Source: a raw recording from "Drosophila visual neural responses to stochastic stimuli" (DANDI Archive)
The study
The authors manipulate single cell types in the fruit fly motion-detection circuit, mainly through ion channel expression, and ask how the timing of their signals affects the speed tuning of the direction-selective T4 (light-edge) and T5 (dark-edge) neurons. T4 receives excitation from Mi1 and Tm3 and inhibition from Mi4 and the amacrine cell CT1.

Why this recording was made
It is one of many, from a living female fly with CT1 synapses blocked by tetanus toxin; others include driver-only controls. T4 and T5 express GCaMP6f (brighter when calcium rises), imaged by two-photon at 930 nm in the optic lobe. Left: fluorescence. Right: dF/F against each pixel's 25th percentile in the clip, from -24.5% (black) to +191.8% (white). The clip covers 0 to 59.69 s: the first 780 of 12762 raw frames, 4 averaged per frame, assuming 13 Hz (the series header says 3 Hz). Averaging and smoothing hide fast or fine changes. Frames appear already motion-corrected, so black margins and jumps may occur; stripes or uniform flicker are probably stray stimulus light. Scale, orientation and the stimulus shown are not recorded. No structure is labelled. The excerpt was not chosen for its content and may be uneventful.

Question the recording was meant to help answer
How do T4 and T5 respond to visual stimuli when CT1 output is blocked?

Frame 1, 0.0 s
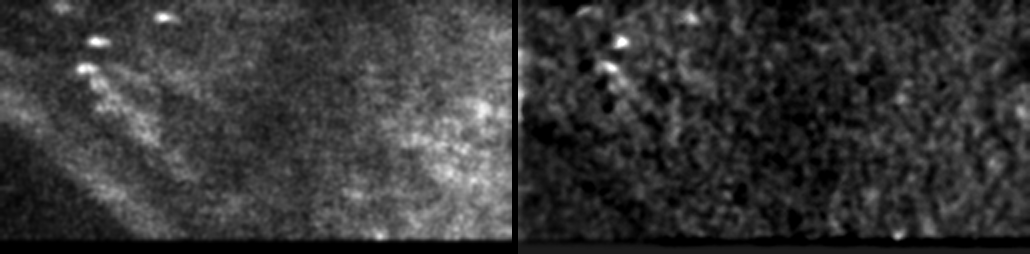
T4 and T5 are small columnar neurons that compute the direction of visual motion. T4 dendrites lie in the deepest medulla layer and T5 dendrites in the first lobula layer, and the axons of both end in four lobula plate layers, one per preferred direction. Direction selectivity comes from combining inputs that arrive from neighbouring points in space with different delays. In T4, Mi1 and Tm3 supply excitation to the middle of the dendrite, while Mi4, C3 and CT1 supply inhibition at its base; in T5, CT1 is the only inhibitory columnar input and makes up a larger share of the total [PMC6338461]. CT1 is one huge GABAergic amacrine cell whose terminals act as nearly independent local units in both layers. Here tetanus toxin cleaves synaptobrevin, so CT1 should release little transmitter, and the experiment asks how T4 and T5 respond without it.

At the start most of the neuropil is near its low-calcium baseline: GCaMP6f fluorescence outlines oblique bands and a broad, patchy neuropil, yet dF/F is weak and grainy across both. The bands are probably a dendritic layer or axon tracts and the broad area perhaps lobula plate terminals, but this view cannot settle it. Only a few compact spots near the end of one band stand out; dark patches beside them suggest slight tissue displacement as much as local calcium entry.

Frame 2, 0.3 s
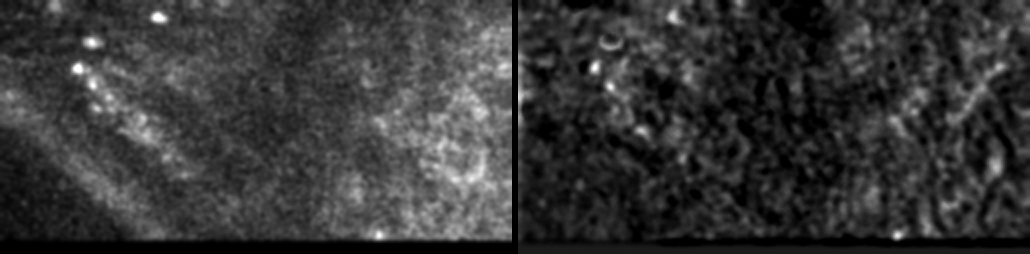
T4 and T5 show no clear calcium response over this third of a second; the brain mostly moves. The compact bright spots and the oblique bands shift together sideways, and the spots, smeared at the start, are now rounder, so the tissue was probably still moving during the first averaged frame. Muscle contraction or hemolymph pumping in the living fly could cause this, but neither is visible. In dF/F, one spot becomes a crescent around a dark centre, the mark of displacement, which strengthens the earlier caution about these spots.

In the broad patchy neuropil, thin oblique lines now stand out in dF/F beside dark ones, while fluorescence resolves finer, loop-like texture. These lines are probably neurites or terminal borders shifted relative to their baseline, or brought into focus. Calcium entry into one T4 or T5 branch is possible, but would need to persist once the tissue settles. Nothing here yet bears on the loss of CT1 output.

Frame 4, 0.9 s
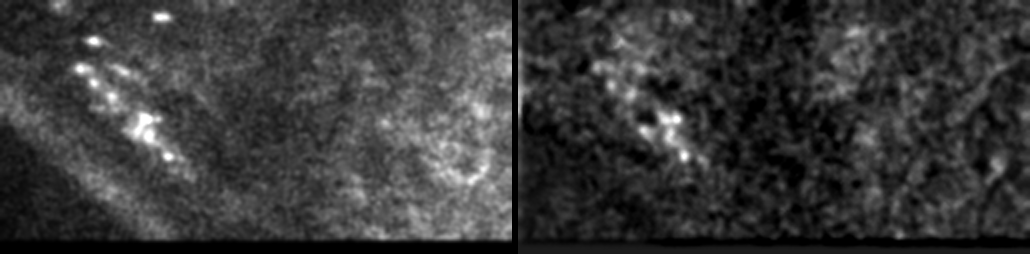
Two local groups of T4 or T5 neurites now probably take up calcium. Within about 0.3 s, beads along the middle and lower part of the inner oblique band brighten in both fluorescence and dF/F, and they stay bright at 0.9 s. The isolated spots beyond the band's end keep their brightness and the outer band stays steady, so displacement alone cannot explain it. A spot at the field's edge dims at 0.9 s, but it was bright at 0.6 s when the beads had already risen, so a focus shift is an unlikely cause.

The strongest dF/F moves from one bead to close neighbours while the lowest bead stays active. Depolarisation opening calcium channels in adjacent columns could do this, since these neurons map neighbouring points in space, but two time steps cannot establish a travelling response. Over the same frames a diffuse patch of neuropil between the band and the terminal area also rises, to about 40% dF/F, so activity is not confined to the band. The oblique line in the terminal area fades, as earlier motion would explain. Without the stimulus or a control, none of this can be attributed to lost CT1 inhibition.

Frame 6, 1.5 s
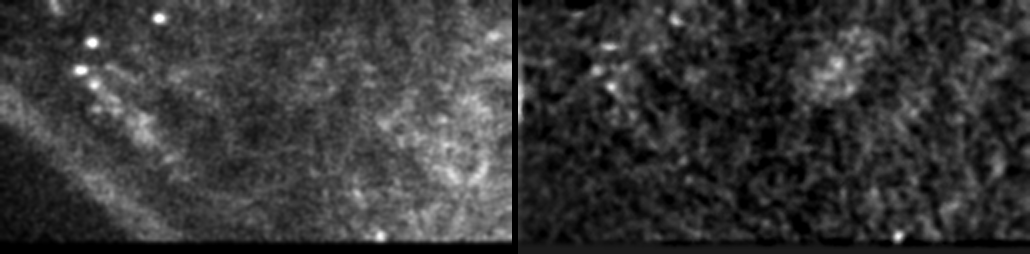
The T4 or T5 neurites in the inner band return close to baseline: the lower beads lose half of their dF/F by 1.2 s and nearly all by 1.5 s, while fluorescence keeps only a dimmer band. Calcium pumped out of the cytosol and released by GCaMP6f could produce so quick a fall. The edge spot is bright again at 1.2 s, but it was also bright while the beads were rising and the isolated spots stay steady throughout, so focus accounts for little of the bead signal. Four of five other flies in this dataset also brighten briefly in their first two to three seconds, so this may be a response to the start of the stimulus or of scanning.

The diffuse patch of neuropil between the band and the brighter terminal area behaves differently. Its dF/F, present since 0.6 s, persists and strengthens slightly, to about 50%, without the paired dark edge of displacement. Neighbouring T4 or T5 processes are probably depolarising together there, but the fluorescence change is slight, and neither their identity nor a CT1 effect can be inferred.

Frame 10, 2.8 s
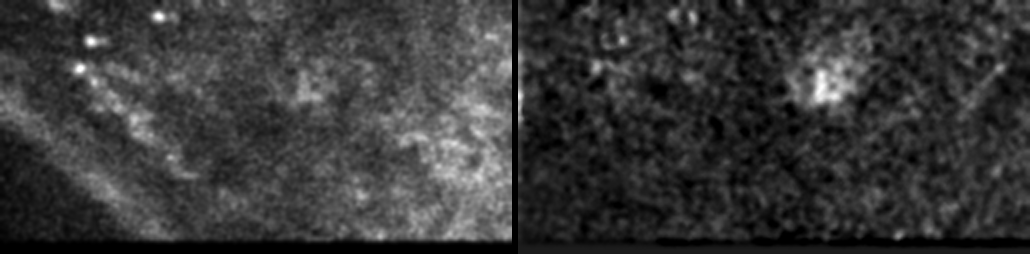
A compact group of T4 or T5 processes between the inner band and the terminal area is now probably taking up calcium. Its dF/F, diffuse at 1.5 s, builds over about a second and is strongest at 2.5 to 2.8 s, and raw fluorescence, barely raised before, now shows a distinct patch at the same place. The isolated spots still jitter and the edge spot dims, so focus is not fixed, but the inner band and most of the neuropil show no matching rise. This strengthens my last reading.

GCaMP6f usually decays within several hundred milliseconds, so growth this long suggests continued calcium entry, probably from sustained or repeated depolarisation. The strongest activity also shifts toward the patch's inner-band side, where it forms small bright clusters around darker gaps. Neighbouring columns may be recruited in turn, by a stimulus or spontaneously; uneven focus could mimic this. Lines in the terminal area come and go, as displacement would produce. Reduced CT1 inhibition could prolong such activity, but nothing here tests that.

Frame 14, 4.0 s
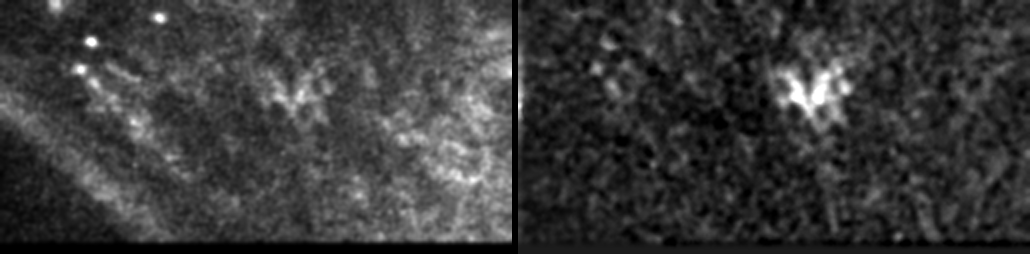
The same compact group of T4 or T5 processes is still taking up calcium, now more strongly. After little change at 3.1 s, dF/F steps up by 3.4 s and stays high to 4.0 s, and raw fluorescence brightens in the same shape. The inner band and terminal area show no comparable rise, so neither a global signal nor focus drift alone explains this. More than two seconds of activity outlasts GCaMP6f's usual decay, so calcium entry is probably continuing or repeating.

The diffuse patch resolves into converging, V-shaped branches around dark gaps, probably active neurites surrounding unlabelled or inactive processes, though a small focus change could sharpen them too. The activity also keeps moving: the upper part where it began fades, the side toward the terminal area passes its maximum at 3.4 s, and the inner-band side and the part below the junction are still gaining. The centre of the active area has shifted steadily in one direction since about 1 s, which supports recruitment of neighbouring columns in turn. A stimulus moving through their receptive fields or spontaneous input could drive this, and CT1's contribution remains untested.

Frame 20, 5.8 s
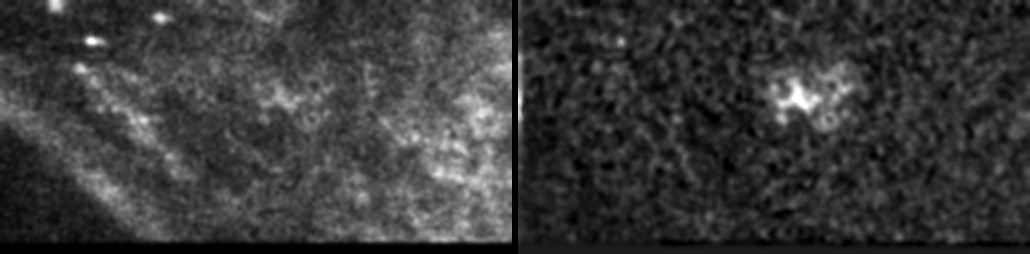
The same group of T4 or T5 processes stays calcium-loaded, but its activity is shifting rather than simply ending. The centre of the group has passed its peak, with dF/F declining gradually from about 135% at 4.0 s to about 100% at 5.8 s and raw fluorescence dimming in step. Over the same time the inner-band side rises from about 67% to 91% and holds a bright core at 5.8 s. A brief input would have let GCaMP6f decay much further by now, so calcium entry probably continues, with the drive passing to neighbouring columns nearer the inner band.

The arm toward the terminal area breaks into faint rings but keeps most of its 4.0 s signal; the uppermost part, where the activity began, falls furthest. The isolated spots smear sideways at 5.8 s, so motion accounts for some of the frame-to-frame reshaping. A faint thread below the junction, clearest around 4.3 s, could be a neurite leaving the group; it is not clear at 5.8 s. The quiet surrounding neuropil shows that the activity remains local, and CT1's role is still untested.

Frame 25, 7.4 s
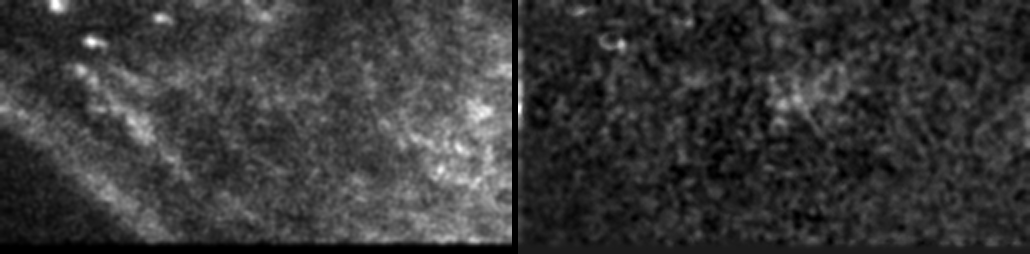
The T4 or T5 group is now clearing its calcium as its drive tapers. Its dF/F falls in steps from 5.8 to 6.8 s, leaving a patchy signal of about half the 5.8 s level at 7.4 s, and in raw fluorescence the group almost merges with the surrounding neuropil. Calcium pumps and exchangers would lower cytosolic calcium and let GCaMP6f dim. A decline over more than a second, with the last part level rather than falling, suggests that input weakened or that cells stopped at different times, rather than one abrupt end.

A thin, straight process running from the bright core toward the lower terminal area is clear at 6.5 s, including in raw fluorescence. It is lost by 7.1 s and faintly back at 7.4 s along the same path, so it is probably an existing neurite of this group crossing the focal plane, which supports my earlier guess about the thread. An isolated spot turns ring-like in dF/F at 7.4 s, confirming continued movement. Whether lost CT1 output prolonged this activity remains untested.

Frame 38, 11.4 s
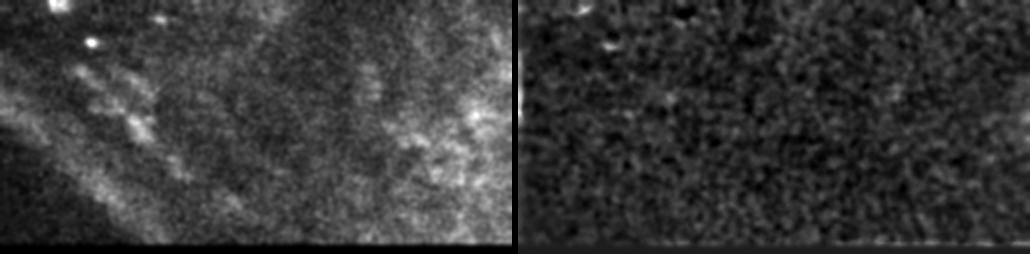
The active T4 or T5 group finishes clearing its calcium and returns to baseline. Its core still holds a compact dF/F signal at 8.0 s while the ring-like arm toward the terminal area fades; the core weakens through 9.2 s, when the inner-band side is the strongest part left, and all of it is lost in the noise by about 10 s. GCaMP6f left to decay alone should not have kept the core up this long, so a few cells probably kept receiving weak input until about 9 s. Counting the early diffuse patch, the whole episode lasted about nine seconds, and its centre moved by more than half the group's width toward the inner band. That fits sustained input handed from column to column better than one brief response.

The inner band meanwhile resolves into two rows of beads, and an oval patch emerges beside the terminal area, with almost no matching dF/F. That suggests a slow focus shift rather than new calcium entry, and it may have hastened the group's disappearance. Whether lost CT1 inhibition prolonged the episode remains untested.

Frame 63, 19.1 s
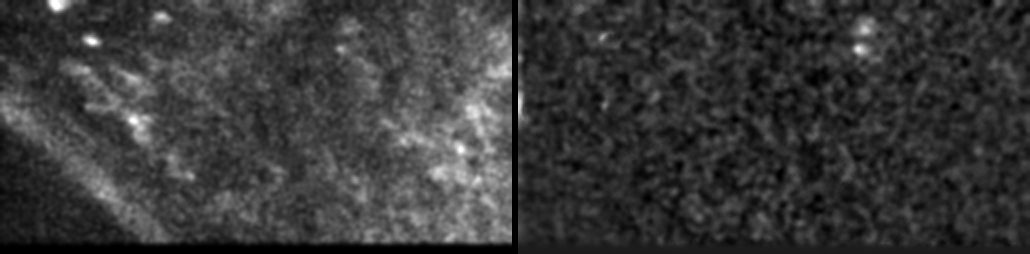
The T4 and T5 processes stay near baseline for more than six seconds, with only grainy dF/F through 17.8 s, so the earlier group does not resume its activity. If losing CT1 output leaves these neurons more excitable, that does not appear here as continuous activity.

From about 18.2 s, two compact, neighbouring sites beside the oval patch probably take up calcium. Both begin as faint patches and rise together over about a second, to roughly 75% dF/F at 19.1 s, with small new spots in raw fluorescence and no paired dark edge of displacement. They lie within the area where the first group's activity began. Their bead-like form suggests swellings on one neurite or two adjacent terminals, where calcium channels opening on depolarisation would raise calcium locally. The shared onset suggests a common input.

A focus change is a weak alternative: the oval patch keeps its brightness and the surrounding neuropil its texture as the sites appear, and the tissue hardly moves. A rise this slow points to repeated or growing input, since GCaMP6f itself responds faster.

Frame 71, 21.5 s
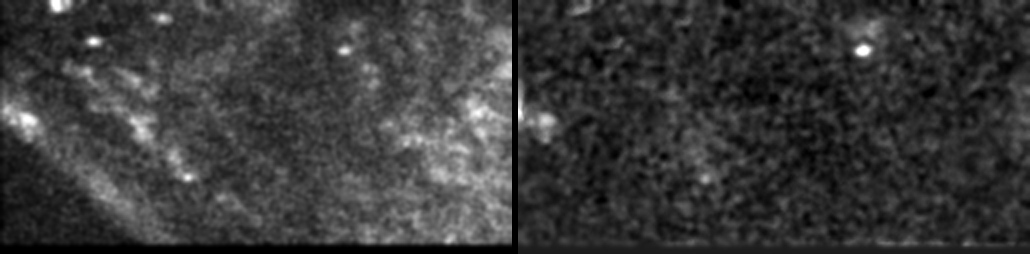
T4 or T5 processes in the outer band now probably take up calcium, the first clear rise there. At the band's end by the field's edge, dF/F appears faintly by 20.0 s, is distinct by 20.6 s and peaks at 21.2 s, and raw fluorescence brightens to match. The rest of the band does not rise, so a few neighbouring columns are probably depolarised rather than the whole layer. The growth over about a second suggests continuing calcium entry.

A lower bead of the inner band follows nearly the same course: it starts by 20.6 s, peaks at 21.2 s and is still raised at 21.5 s. Shared input to matching columns could activate both bands, and the similar timing supports that, though no connecting process is visible.

The paired sites beside the oval patch have now lasted about three seconds and are strongest at 21.2 to 21.5 s, which favours calcium entry over a momentary focus shift. They fluctuate, and at 21.5 s the lower becomes one intense spot while its neighbour blurs. Repeated depolarisation could do this, but so could small movements, which the isolated spots still show. CT1's role remains untested.

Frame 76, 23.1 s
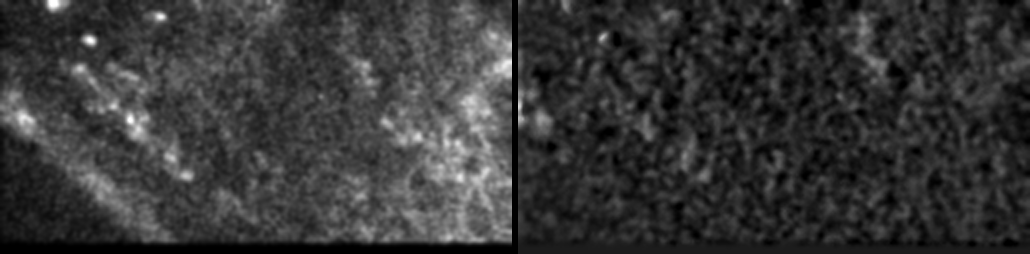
The paired T4 or T5 sites beside the oval patch now clear most of their calcium. The intense lower site weakens by 21.8 s while its upper neighbour sharpens again; both fade through 22.2 s and are low by 22.5 s, and the small raw-fluorescence spots go with them. A fall within about a second suits GCaMP6f after calcium entry weakens, with pumps and exchangers clearing the cytosol. The isolated spots change little meanwhile, which argues against a large focus shift. A weaker signal returns to the pair at 23.1 s, but the tissue jumps sideways in that frame, so renewed entry is uncertain.

As the sites fade, the adjoining oval patch carries weak, diffuse dF/F, highest at 22.5 s. Calcium may rise briefly in a neighbouring process, but this patch has appeared before with changing focus. By 23.1 s its dF/F lies beside a dark gap and the terminal area resolves into loops, so movement shapes that last pattern.

The outer-band end stays raised and declines more slowly, and the lower inner-band bead declines with it, probably because input to both continues. CT1's contribution remains untested.

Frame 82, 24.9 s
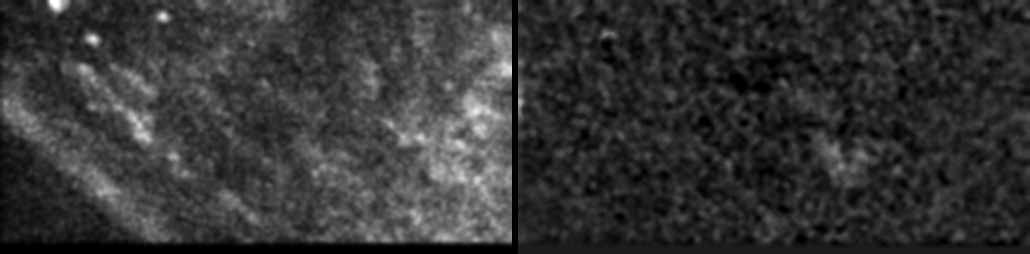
The T4 or T5 processes of the outer band finish clearing their calcium: the raised dF/F at the band's end is weaker by 23.4 s and nearly lost by about 23.7 s, and its bright raw-fluorescence bead dims into the band. Input there has probably ended. The signal by the oval patch drops by half within 0.6 s, and no clear new response follows for roughly a second.

At 24.9 s a compact group between the inner band and terminal area probably begins taking up calcium. Its diffuse, V-shaped dF/F is at most hinted at by 24.6 s, and raw fluorescence rises only slightly. The form resembles the group active until about 9 s, but measured against the isolated spots and bands this one lies farther from the spots, by nearly the earlier group's width, with little overlap. So a different set of columns is probably receiving drive, from a stimulus or spontaneously. However, the inner-band beads smear and the terminal loops blur in that frame, so motion or focus could contribute; persistence would support calcium entry. CT1's role remains untested.

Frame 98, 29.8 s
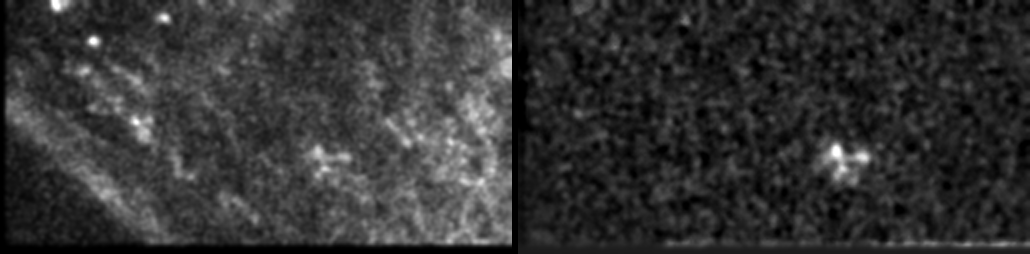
The new compact T4 or T5 group between the inner band and terminal area stays calcium-loaded for nearly five seconds, which supports calcium entry over the motion reading I left open at 24.9 s. Its dF/F is clearly stronger by 25.2 s and remains high through 29.8 s, with a matching branched patch in raw fluorescence, while the inner band and terminal area show no comparable rise. GCaMP6f would have decayed well within this time, so input is probably sustained or repeated.

Unlike the first group, this one keeps its place: its centre hardly moves, and a knob toward the inner band, a lower limb and an arm toward the terminal area stay active together. The lower limb nearly matches the knob around 28.3 s and the knob leads at 29.5 to 29.8 s, so different neurites may vary in strength, though small focus changes could also reweight them. A fixed set of columns under lasting drive fits better here than a response passing from column to column. Whether lost CT1 inhibition prolongs it remains untested.

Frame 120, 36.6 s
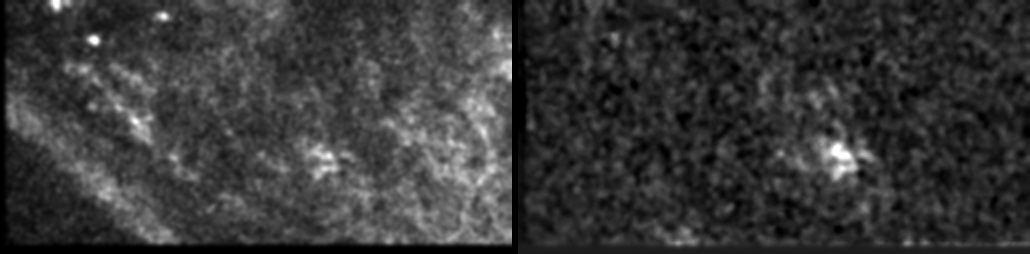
The compact T4 or T5 group loses much of its calcium and then takes it up again, so its episode comes in at least two bouts. dF/F drops by 30.8 s to a dim, diffuse patch that persists through 33.2 s, then recovers from 33.8 s, exceeds its earlier level by 34.5 s and stays high to 36.6 s, with raw fluorescence dimming and brightening in step. A low plateau lasting about two seconds outlasts GCaMP6f's usual decay, so weak calcium entry probably continued before stronger depolarisation resumed. This favours input that waxes and wanes over one constant drive. The isolated spots change little, though the terminal loops reshape, so focus may contribute.

The upper knob and lower limb recover together. The lower end of the outer band also rises from about 33.8 s, in dF/F and raw fluorescence, while neuropil beside it hardly changes; movement of the field edge would not pick out the band, so columns there probably share the drive. A patch above the group, faint earlier, is clear by 36.6 s, as is a weak process nearer the inner band, perhaps recruited neighbours. Whether the stimulus or lost CT1 inhibition drives these bouts remains untested.

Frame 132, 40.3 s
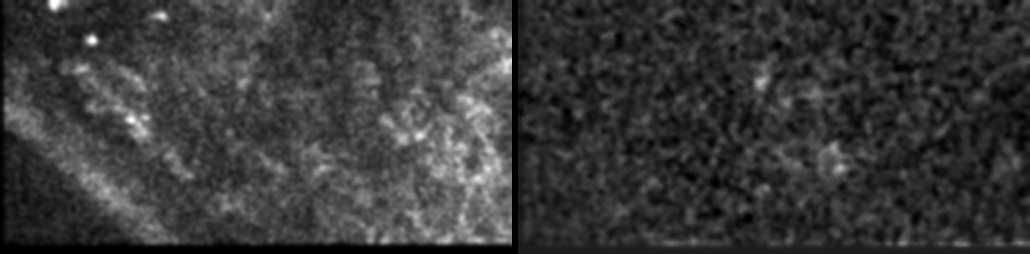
The compact T4 or T5 group holds its calcium high for about two more seconds, then clears most of it, ending the strong bout that was under way by 34.5 s. dF/F in the knob, lower limb and arm toward the terminal area stays strong through 38.8 s, weakens by 39.4 s and falls steeply after that, leaving a faint ring at 40.3 s; raw fluorescence dims in step. The parts fall together within about 1.5 s, which suits loss of shared drive followed by calcium extrusion and GCaMP6f decay. The lower end of the outer band follows: it stays raised to 39 s and is falling by 40 s, so its columns were probably driven together with the group rather than merely moving.

At 38.5 to 39.1 s a thin, bent process links the group toward the inner band, probably an active neurite. The patch above the group peaks near 38.2 s and fades more slowly than the group, which supports recruited neighbours, and the process nearer the inner band, active since about 35 s, remains as a small spot at 40.3 s. Activity thus appears to have spread from the group toward the inner band. CT1's role is still untested.

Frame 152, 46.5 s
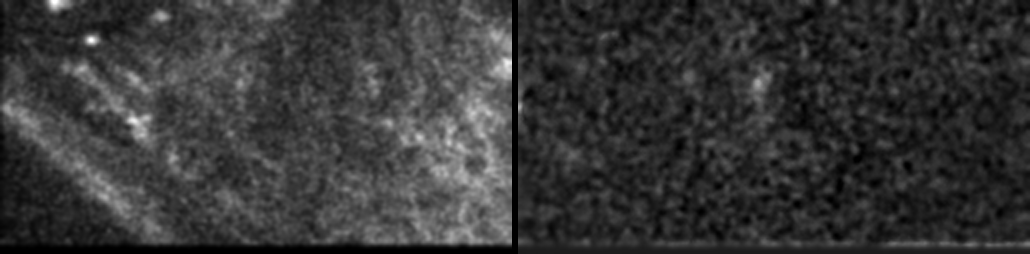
The compact T4 or T5 group finishes clearing its calcium, with its ring-like dF/F remnant gone by 41.2 s, and it does not become active again in these samples. Its input has probably ended, leaving pumps and exchangers to bring calcium down.

The small site nearer the inner band does not follow it. It becomes a beaded line at 41.2 s and a brighter process with a thin tail at 43.4 s, then weakens at 44.3 to 45.5 s and is compact again at 46.5 s. A faint raw-fluorescence streak matches it, clearest at 43.4 s. Six seconds outlasts GCaMP6f's usual decay, so one or a few neurites probably receive weak, continuing or repeated input, separate from the group's drive.

Its fluctuations are less secure: the isolated spots gain bright and dark edges at 42.5 and 44.3 s, and the outer band narrows at 46.5 s, so motion and focus contribute. CT1's role remains untested.

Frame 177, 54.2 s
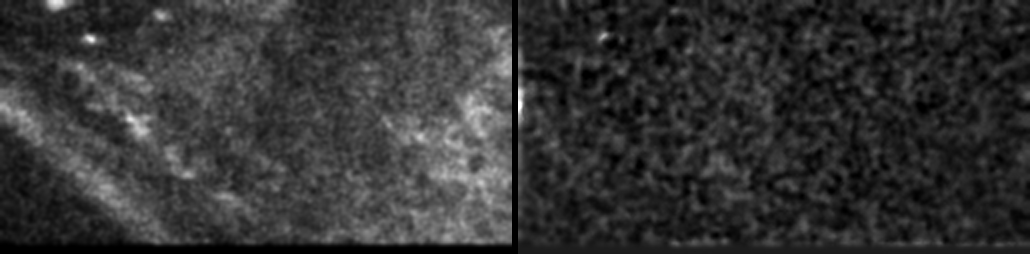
The small T4 or T5 site near the inner band loses most of its drive and clears much of its calcium. Its dF/F opens into a hook around a dark centre at 47.7 s, with a faint matching loop in raw fluorescence, as an active neurite curving around an unlabelled process would look. At 49.2 s it is a branched patch as strong as before, in a frame with little displacement. It then weakens from about 50 s, is briefly compact at 51.7 s and is down to half or less by 52 s. It does not clear completely: a weak signal lingers through 54.2 s, with a thin streak at 53.2 s. Activity traceable since about 35 s far outlasts GCaMP6f decay, which supports weak, repeated input to one or a few neurites.

The tissue also jumps sideways in single frames between 48.6 and 52.0 s, and lower inner-band beads become clearer without matching dF/F, so focus may have reshaped the site and hastened its fading. A broad, faint rise beside the site toward the inner band could be slow focus drift or weak activity. The compact group stays quiet, showing that continuous activity is not the rule here, and CT1's role remains untested.

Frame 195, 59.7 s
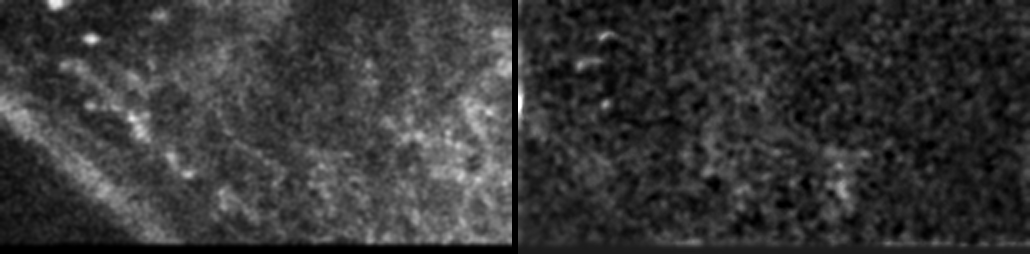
A compact T4 or T5 group between the inner band and terminal area takes up calcium again. It overlaps the lower part of the group active from 24.9 to about 41 s and lies well away from the first one, so some of the second group's processes are probably active again. dF/F is still at noise level at 56.0 s, barely hinted at by 56.9 s, distinct at 57.8 s and strongest at 58.2 to 58.8 s, where it forks around a dark gap; raw fluorescence gains a matching patch. Growth over more than a second suggests continuing calcium entry rather than one brief depolarisation. The lower end of the outer band rises weakly too at 58.5 s, as it did when the second group was strong, which again suggests that the two share input.

At 59.7 s the signal is weaker and more elongated, but isolated spots turn into crescents and inner-band beads sharpen, so focus may explain part of that. A thin process resolved in raw fluorescence, running toward the group with little dF/F, is probably an existing neurite brought into focus. The clip ends before the group clears. It shows recurrent local activity, but cannot say whether lost CT1 inhibition changes it.

